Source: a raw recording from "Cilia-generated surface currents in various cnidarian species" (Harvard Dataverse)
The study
The authors filmed live cnidarians of many groups (corals, anemones, corallimorpharians, zoanthids, octocorals, hydrozoans, jellyfish and others) after applying a concentrated suspension of fluorescent beads, to trace any water movement along the body surface. There are usually three specimens or colonies per species; no treatments or controls are recorded.

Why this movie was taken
It is one recording in this species survey, showing colony #1 of Millepora alcicornis, a fire coral (a calcified hydrozoan colony with tiny polyps in pores). Beads of 63-75 µm appear as bright dots or clumps, or as discs when out of focus. Lighting is red fluorescence; tissue and cilia are not labelled, and background tints depend on the lighting. It is a single colour-camera view; the round black border is the edge of the optics. The excerpt has 300 frames, 0.1001 s apart, from 15.0 to 44.9 s of a 46 s video (one frame in 3 kept, image shrunk 4.5x). The time of bead application, orientation and µm per pixel are unknown. Beads can also move by sinking, leftover flow or animal movement, and can stick in mucus; whole-view shifts and focus changes can come from the operator.

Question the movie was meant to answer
Do beads move along the surface of this colony, and if so where, in what direction and how consistently?

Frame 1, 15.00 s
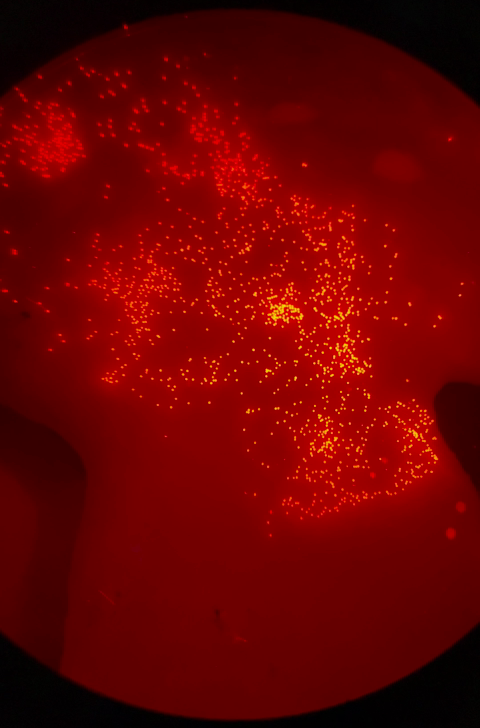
The living surface here is the coenosarc of a fire coral, a thin tissue sheet over a porous calcium carbonate skeleton. In Millepora generally, short feeding polyps (gastrozooids) and slender, mouthless stinging polyps (dactylozooids) emerge from separate pores [PMC9254672], linked beneath the surface by gastrovascular canals that share food. Stony corals are known to move water and particles over their surface with beating epidermal cilia [PMC7200650]. Whether a fire coral does so is less clear: in hydroids the better-studied transport is internal, and in Podocoryna the gastrovascular flow is driven by polyp muscle [PMC4659590]. The beads therefore ask whether this colony's outer epithelium also transports material, or whether prey and sediment are handled mainly by polyps, mucus and ambient flow.

At this moment the colony carries a patchy bead load: dense clusters alternate with sparsely covered areas, and the load ends along a fairly sharp lower margin, probably a colony edge or a turn in its relief. Beads 63-75 µm across readily settle, so clusters could mark hollows, mucus capture or simply where suspension landed; they are not yet evidence of ciliary convergence. The few larger, blurred discs are beads outside the focal plane, possibly still in the water. No polyp can be identified, since tissue is unlabelled, and one frame cannot show whether any bead is being transported.

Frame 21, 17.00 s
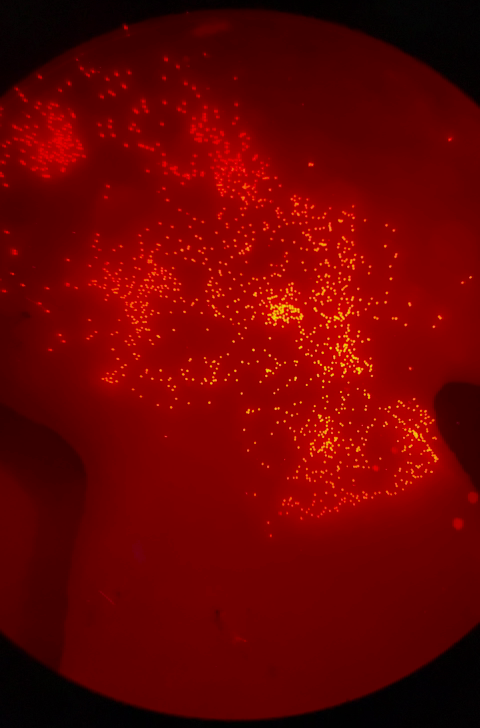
Over these two seconds the coenosarc's dense clusters keep nearly the same bead-by-bead arrangement, but a few focused grains travel along the surface between them. On the flank away from the dark gap, two grains go up the view and slightly toward the colony's middle, about six bead diameters each, roughly 0.2 mm/s scaled from bead size. Another skirts the lower margin by about three diameters, while a small group at the edge of the central cluster and a grain isolated beyond the upper edge each move outward by about two. Most of the load is probably held by weight, relief or mucus, while loosely resting grains can be carried. A slow current or weak cilia could do this.

The water above is moving too. Defocused beads near the lobe beside the dark gap drift obliquely outward and upward in the view, while larger, fainter discs farther up travel the other way, toward the colony's loaded area, so the earlier guess that these discs are suspended now looks right. A very blurred disc over the far flank also moves away from the middle and down the view, opposite to the focused grains beneath. Opposing drift at different degrees of defocus suggests layered or recirculating flow, perhaps left over from bead application.

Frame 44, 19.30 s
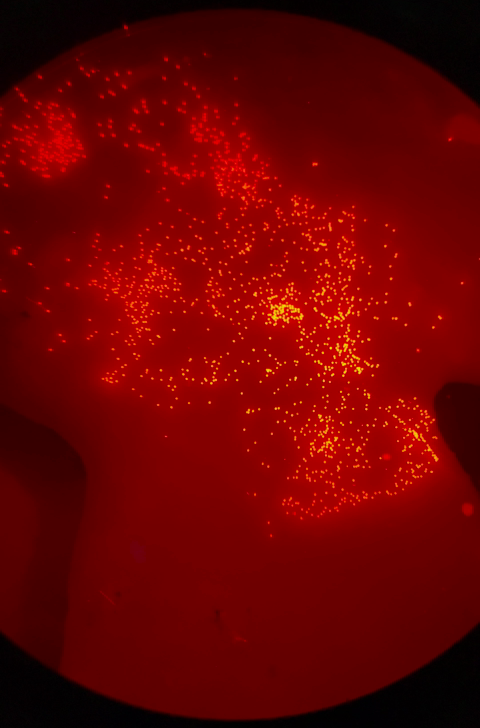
The coenosarc still retains most of its load, but not uniformly. At the outer edge of the central cluster, above the lobe, a few focused beads creep outward and then upward by two to three bead diameters while their immediate neighbours stay put. That selectivity argues against a view shift and suggests uneven adhesion: probably some grains are held by mucus or relief while loosely resting ones can be nudged along. The same holds elsewhere: a grain passing along the lower margin covers nearly five diameters between resting ones, and two on the flank away from the gap keep going up the view at 0.2-0.3 mm/s.

The creeping beads near the lobe go roughly the same way as the water. A nearly focused bead between cluster and dark gap travels between six and seven bead diameters outward and up the view, roughly 0.2 mm/s, and blurred beads beside and over the lobe follow similar paths at comparable speeds. Because beads at different focal depths move together there, a broad current explains this more simply than a thin ciliary layer, though cilia could contribute. The focused grains on the far flank are a harder case, since they move as fast close to the tissue. Elsewhere the flow differs: a faint bead over the dark gap drifts up and inward.

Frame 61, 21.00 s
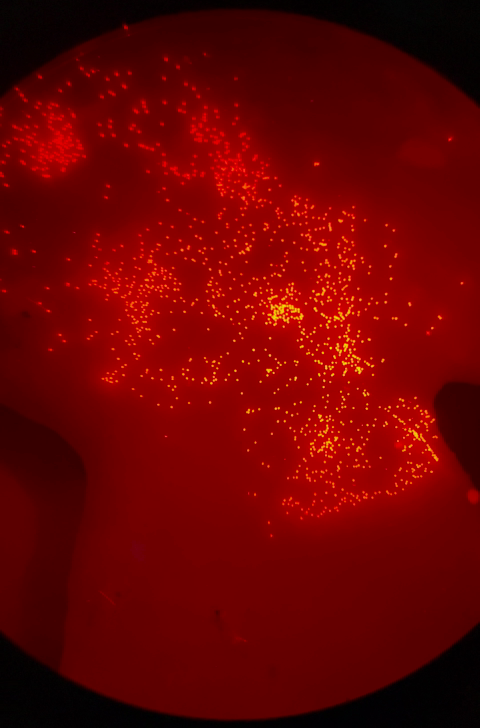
The colony surface keeps most of its settled load while water carries a few beads past it, and this interval lets the two be compared side by side. The nearly focused bead between the central cluster and the dark gap travels another six or so diameters outward and up the view, about 0.25 mm/s, and comes up beside a few resting beads that stay nearly put. It is probably just above the coenosarc, while those are held by contact, weight or mucus.

At the cluster edge, a small bead group keeps creeping outward and up, two to three diameters, and now stands clear of its neighbours. Slow creep beneath faster beads is what grains dragged by overlying water would show. Not all surface grains are slow, however: one on the flank away from the gap still runs up the view at nearly 0.3 mm/s, as sharply focused as its resting neighbours, and one follows the lower margin at about 0.15 mm/s. Water close to the tissue is therefore moving, and friction or sticking probably decides which grains follow. Weak cilia or a current could each supply that motion.

The large, faint disc beyond the colony's upper edge moves faster still and inward, passing a stationary bead, which further supports layered or recirculating ambient flow.

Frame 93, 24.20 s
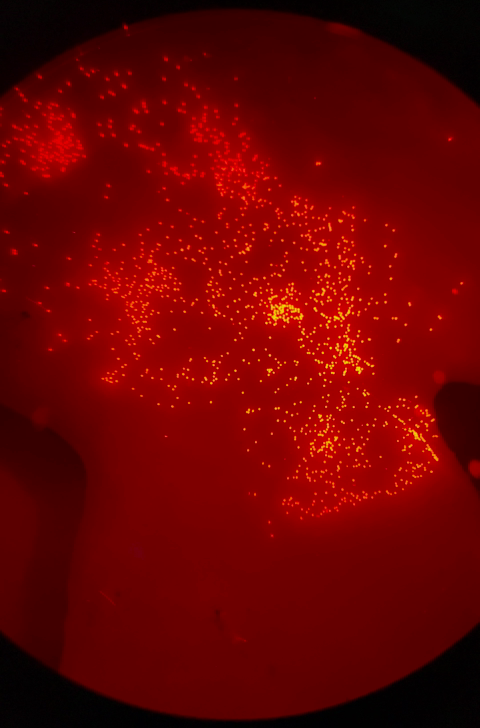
The colony is losing a few grains at its edge to moving water, while the coenosarc holds most of the rest. The small bead group that had been creeping from the central cluster now travels about nine more diameters outward and up the view, starting slowly and speeding up as it clears its neighbours, to average about 0.2 mm/s. Probably it escaped contact or mucus and entered faster flow, so I would no longer call it simple dragging along the surface.

The bead ahead of it passes resting grains at nearly 0.4 mm/s and grows blurrier, consistent with leaving the surface's focal plane. Discs over the lobe and along the dark gap also drift up the view, so the current here is steady and extends beyond a thin ciliary layer; cilia could still contribute.

The settled load itself is creeping. About one grain in fourteen shifts by more than a third of a bead diameter, near the lobe mostly outward and up. On the lobe, stragglers just below the diagonal bead line move up into it and stop, so the line grows narrower and straighter. It behaves like a barrier across the creep: a ledge, groove or mucus strand would do this, and it need not be a ciliary track. On the flank away from the gap, one of the travelling grains slows nearly to rest.

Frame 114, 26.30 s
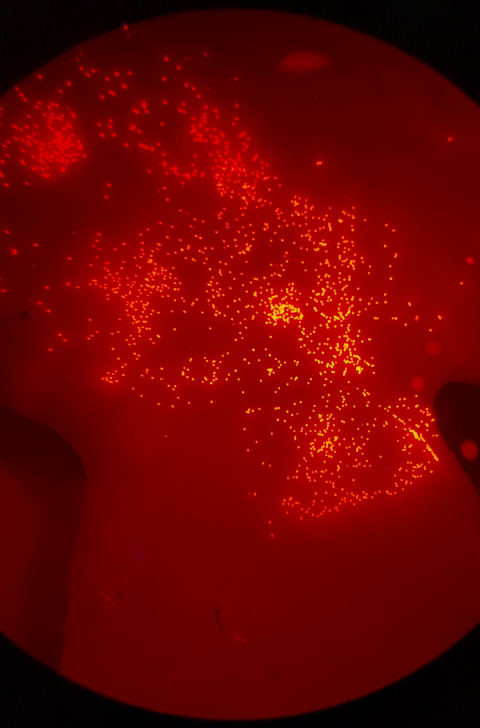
The water beside the colony is carrying off the group of grains the coenosarc released earlier, and no further beads clearly leave the cluster edge. The escaped group passes between resting grains that stay put, covering about ten bead diameters outward and up the view at roughly 0.3 mm/s (scaled from bead size). That is faster than its earlier average and close to the bead ahead of it. It also blurs, so it is probably rising out of the slow layer near the tissue into faster flow.

More defocused discs near the lobe travel up the view at similar speed, but drift slightly inward, so flow direction differs with depth or place. A large blurred body beyond the upper edge moves inward and down, while a faint disc across the colony drifts away and leaves view. This favours recirculating ambient flow.

On the coenosarc, loose grains on the lobe and in the lower part of the central cluster keep creeping outward and up, most by less than a bead diameter. On the flank away from the gap, the last of the two fast surface grains slows sharply after a run of over 35 diameters, so the surface catches grains as well as losing them. Weak cilia or slow water could move these grains; contact, relief or mucus probably stops them.

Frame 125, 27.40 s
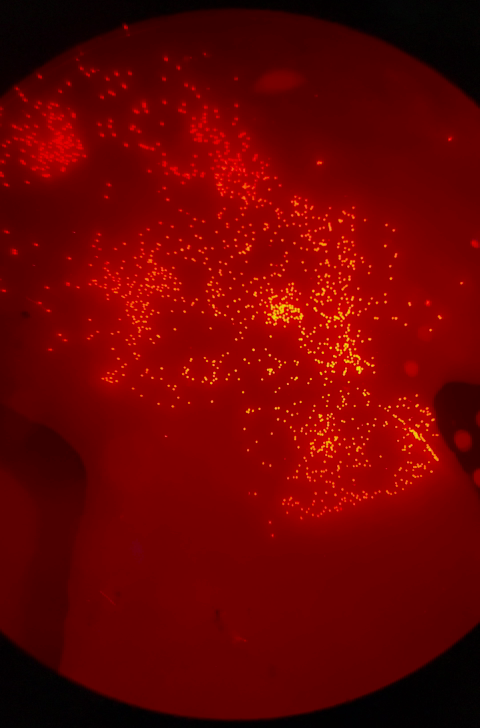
The water over the colony margin is moving in layers while the coenosarc keeps its load; I see no new release from the clusters. The escaped bead group covers about six more diameters outward and up the view, at roughly 0.4 mm/s, and the bead ahead of it moves at a similar rate but more steeply up the view. The blurred disc just behind the group moves up and inward at nearly the same apparent speed, about 60 degrees off the group's heading. Because they are so close together, depth now explains the difference better than place.

Such turning with depth fits recirculation or water steered by the colony's relief. Ciliary drive near the epithelium could also add a separate direction, but resting grains beside the group's path do not respond. More discs enter inward over the dark gap, and the large blurred body beyond the upper edge keeps moving inward and down, so ambient water still carries suspended beads in from outside the view.

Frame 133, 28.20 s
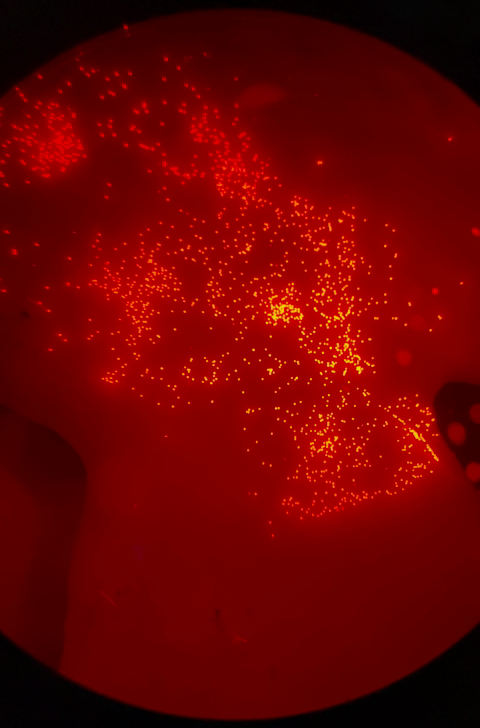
The coenosarc holds nearly all its load through this interval: the clusters and the bead line on the lobe keep their arrangement, with no new release that I can see. One focused grain does travel on the surface, passing between resting grains low on the flank away from the gap, about one bead diameter toward the colony's middle, near 0.1 mm/s.

Water above continues to do most of the transporting. The escaped group covers another five or so bead diameters at roughly 0.4 mm/s, now more up the view than outward, and the bead ahead of it travels almost straight up. The group is therefore probably not speeding up much further.

Defocused discs nearby and over the dark gap instead move up and inward. Several discs with different amounts of blur share that heading, which supports a broad, coherent layer of water rather than wandering single beads. The large blurred body beyond the upper edge moves inward and down, faster still in the view, so inward flow reaches the colony from two sides. That is consistent with recirculation, though the chamber's flow is unknown. Grains resting beside these paths do not respond; the one surface traveller shows that near-tissue motion exists, but a single grain cannot say whether cilia or slow water drives it.

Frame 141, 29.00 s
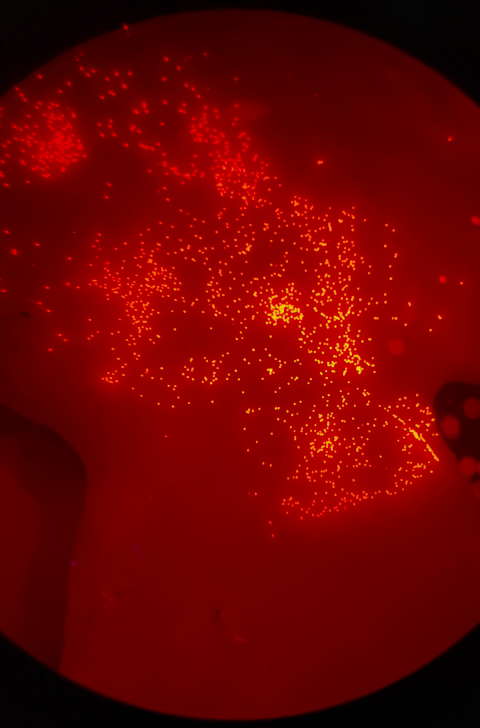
The coenosarc neither releases nor gains beads that I can see over these 0.8 s: the clusters and the bead line on the lobe hold their arrangement. Only the focused grain low on the flank away from the gap moves by another diameter toward the colony's middle, again at about 0.1 mm/s while its neighbours rest, so it is loosely held rather than pushed by moving tissue. No local group twitches or spreads, so there is no sign of polyps pushing up through the load, although unlabelled polyps between beads would be missed.

The water keeps its layered pattern. The escaped group travels another four or five bead diameters up the view and slightly outward, still near 0.4 mm/s, while the bead ahead goes almost straight up. The nearby blurred disc matches that speed but heads up and inward. Discs over the dark gap follow the same general heading more slowly, roughly 0.2-0.3 mm/s, and another enters behind them, so this is a sustained stream with a speed gradient. Beyond the upper edge, the large blurred body still moves inward and down, becoming fainter, probably farther out of focus. Ambient circulation remains the simpler explanation for the suspended beads; the surface grain could be moved by it or by weak cilia.

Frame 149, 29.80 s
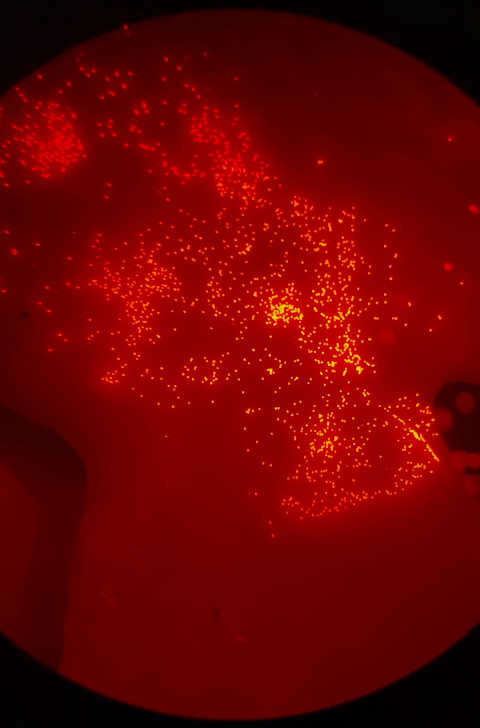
The coenosarc still holds nearly all its grains with no visible release or capture, while the water beside the colony appears to turn back over it. The bead ahead of the escaped group had been rising almost straight up the view and now also drifts slightly inward, at roughly 0.3 mm/s. The group follows with a lesser turn, about four or five bead diameters up and still a little outward. Their headings have rotated step by step since they left the margin, so depth alone no longer explains the different directions; a curved current path probably contributes.

The blurred disc near the central cluster goes up and inward at a little over 0.4 mm/s, passing toward resting grains that do not stir. Discs over the dark gap keep the same heading at about 0.3 mm/s, with more entering behind, and one now overlaps the lobe. Such curving, sustained inflow fits recirculating water.

At the surface, the focused grain low on the far flank advances another diameter or so toward the middle, a quarter as fast as the disc. It goes nearly opposite in the sideways sense to the inward discs over the lobe, so it is not simply following their layer; near-tissue return flow or weak cilia could each carry it.

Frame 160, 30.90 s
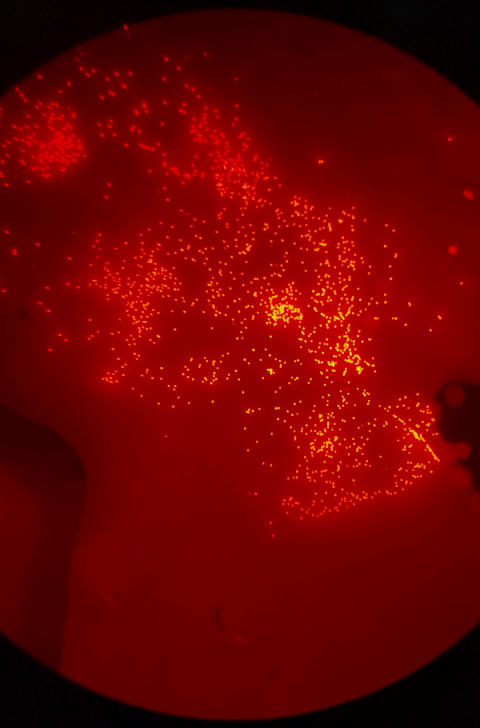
The coenosarc again keeps nearly all its load while the water brings suspended beads over it without depositing any of them that I can see. The blurred disc that was nearing the grains outside the central cluster now overlaps them, having moved up and inward at a little over 0.4 mm/s. It does not slow, and the grains beneath do not stir. It is probably carried well above the slow water next to the epithelium, out of reach of mucus or polyps, so its passage says nothing about their ability to capture particles.

The current keeps curving: the bead ahead travels up and inward at about 0.3 mm/s, while the escaped group still goes up and slightly outward at nearly 0.4. Discs from the dark gap move steadily inward and up over the lobe, followed by others. They fade against the brighter background there, so fading need not mean settling.

Two focused grains tell more about the surface. The one on the far flank keeps its steady 0.1 mm/s toward the middle, while the one that had been following the lower margin has slowed to a small fraction of its early speed among resting grains. Sustained flow above with uneven sticking below explains both, without excluding a ciliary contribution.

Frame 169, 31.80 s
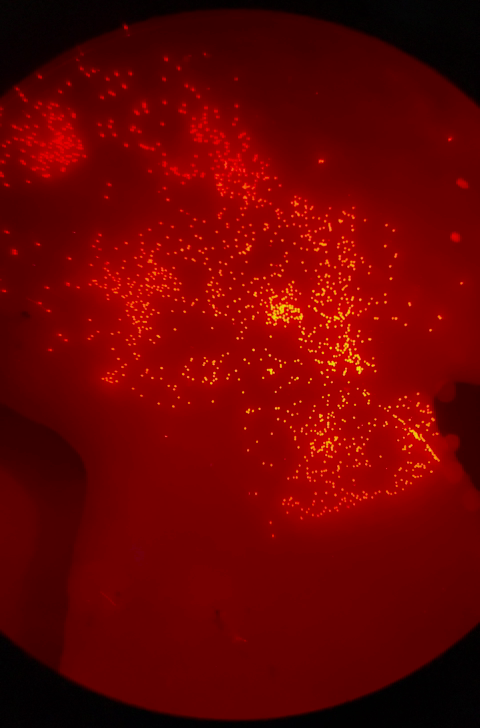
The coenosarc again holds nearly all its grains with no visible release, while water carries beads inward across the colony's outer edge. Three discs spanning the dark gap and the lobe's rim advance together, now more inward than up the view. The one just beside the lobe is fastest at nearly 0.4 mm/s, while the one higher over the gap covers about three bead diameters, roughly 0.25 mm/s. The gap's outline seems to change only because these discs cross its edge, so I see no sign of tissue contracting there. The bead line beneath stays straight and in place, as anchored grains would.

Farther up, the current keeps turning: the bead ahead swings more clearly inward, while the escaped group still rises slightly outward, both a little over 0.3 mm/s. The bead ahead thus increasingly shares the inward heading of incoming discs, which strengthens a curved, probably recirculating path.

Below it, the focused grain on the far flank moves another one to two diameters toward the middle and slightly up, passing resting grains. Some near-tissue motion therefore persists there, though its speed of about 0.1 mm/s is well under that of the suspended beads. It could be slow water or weak cilia.

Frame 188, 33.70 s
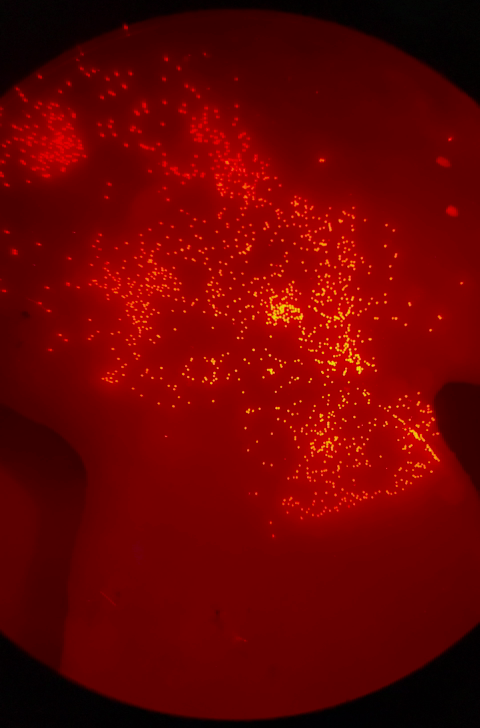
The coenosarc keeps most of its load through this interval, while the curved current now carries the grains it once shed back inward. The escaped group first rises straight up the view, then bends slightly inward, covering about nine bead diameters at roughly 0.3 mm/s. The bead ahead goes more steeply inward at a similar speed. The group thus makes the same turn later on, which strengthens a curved stream and weakens depth as the only reason for differing headings. Neither is seen to settle.

The surface both holds and yields grains. The focused grain that had followed the lower margin for some 26 diameters has come to rest among its neighbours, so contact, relief or mucus there can stop a travelling grain. Meanwhile the one on the far flank gains about three more diameters toward the middle, and a grain inside the corner cluster beyond the upper ridge shifts about two up the view.

The discs over the dark gap cross its rim onto the lobe and fade there, and few follow, leaving the gap with a smooth outline; this confirms that its earlier bumps were beads, not tissue. Since the escaped beads keep their pace, the supply of suspended beads has probably thinned rather than the water stopping. The lobe's bead line does not respond as the discs pass.

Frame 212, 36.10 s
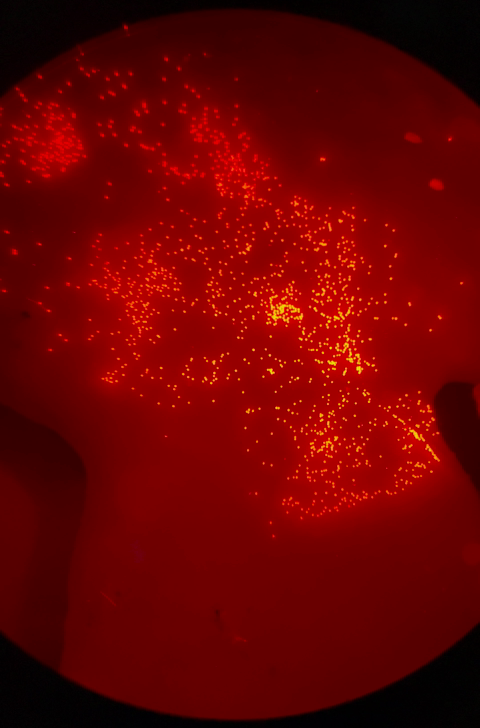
The coenosarc keeps most of its load, while the water swings the beads it once shed further back toward the colony. The escaped group turns gradually, first almost straight up the view and then increasingly inward, covering about ten bead diameters at roughly 0.3 mm/s. The bead ahead travels more directly inward and up, at nearly 0.4 mm/s. Both keep a fairly steady pace, as carried particles would in a sustained, curving current, and they stay blurred, so they are probably still above the tissue.

A large blurred body now enters at the outer side of the dark gap, and a fainter disc lies beyond the lower margin. If these are beads, they weaken my guess that the incoming supply had thinned; the gap was only briefly empty.

On the surface, a grain within the upper cluster has begun to slide outward and up past its neighbours, two to three diameters, while the far-flank grain covers nearly four more toward the middle. The lobe's bead line does not shift. Both movers are far slower than the beads above, and the upper one goes against their inward drift, so they ride something closer to the tissue: a slow return flow, or possibly weak cilia. Ambient recirculation still accounts for the suspended beads.

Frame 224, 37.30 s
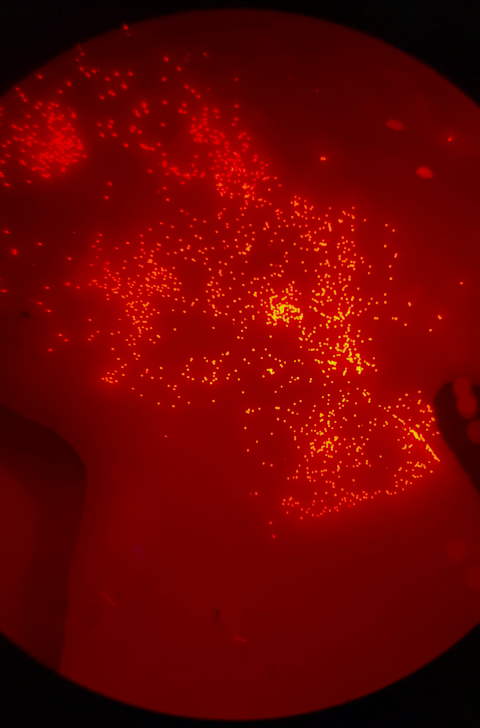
The coenosarc keeps most of its grains, while suspended beads again arrive from beyond its outer edge. The large blurred body over the dark gap resolves into at least two overlapping discs, with a third following, so it was almost certainly beads rather than tissue. They move inward and up the view at roughly 0.3 mm/s, so the earlier guess of a thinning supply was wrong: beads come in irregular bunches. The disc beyond the lower margin travels almost straight inward at a similar speed, with another behind it, so inflow also crosses ground that carries no settled beads.

The escaped group now heads about equally inward and up at roughly 0.3 mm/s, and the bead ahead moves more inward at about 0.4. The broad inflow and continued turn suit ambient circulation. Distant ciliary pumping could add to it.

Near the tissue the same two grains keep moving at about 0.1 mm/s: the one in the upper cluster slips outward and up between its neighbours, and the one on the far flank continues toward the middle. Most grains around them rest, so what differs is probably how firmly each is held. Their steadiness shows that water beside the epithelium still moves, without showing what moves it.

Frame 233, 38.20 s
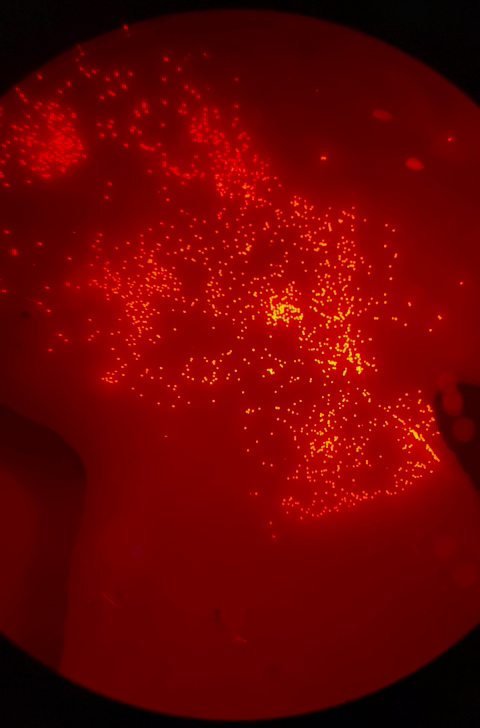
The water is now sweeping beads inward along the whole outer side of the colony, while most grains on the coenosarc beneath stay where they are. The touching pair over the dark gap covers about five bead diameters, roughly 0.35-0.4 mm/s, now mostly inward, and its leading disc crosses onto the colony's edge. The pair holds its spacing and orientation, so both beads probably ride in the same layer with little shear. The third disc follows at about 0.3 mm/s, as do the two beyond the lower margin, also mainly inward.

Higher up, the escaped group still goes about equally inward and up at a little over 0.3 mm/s, with the bead ahead at about 0.45. Such similar motion across separate regions, including ground with no settled beads, fits a broad ambient current. The lobe's bead line does not shift even as discs pass nearby.

The grain sliding through the upper cluster moves another diameter or more outward and up, opposite to the inward sweep overhead, and the far-flank grain another diameter toward the middle. Near-surface motion therefore differs from the visible water above it, as a return flow or a weak ciliary layer would, and only loosely held grains reveal it.

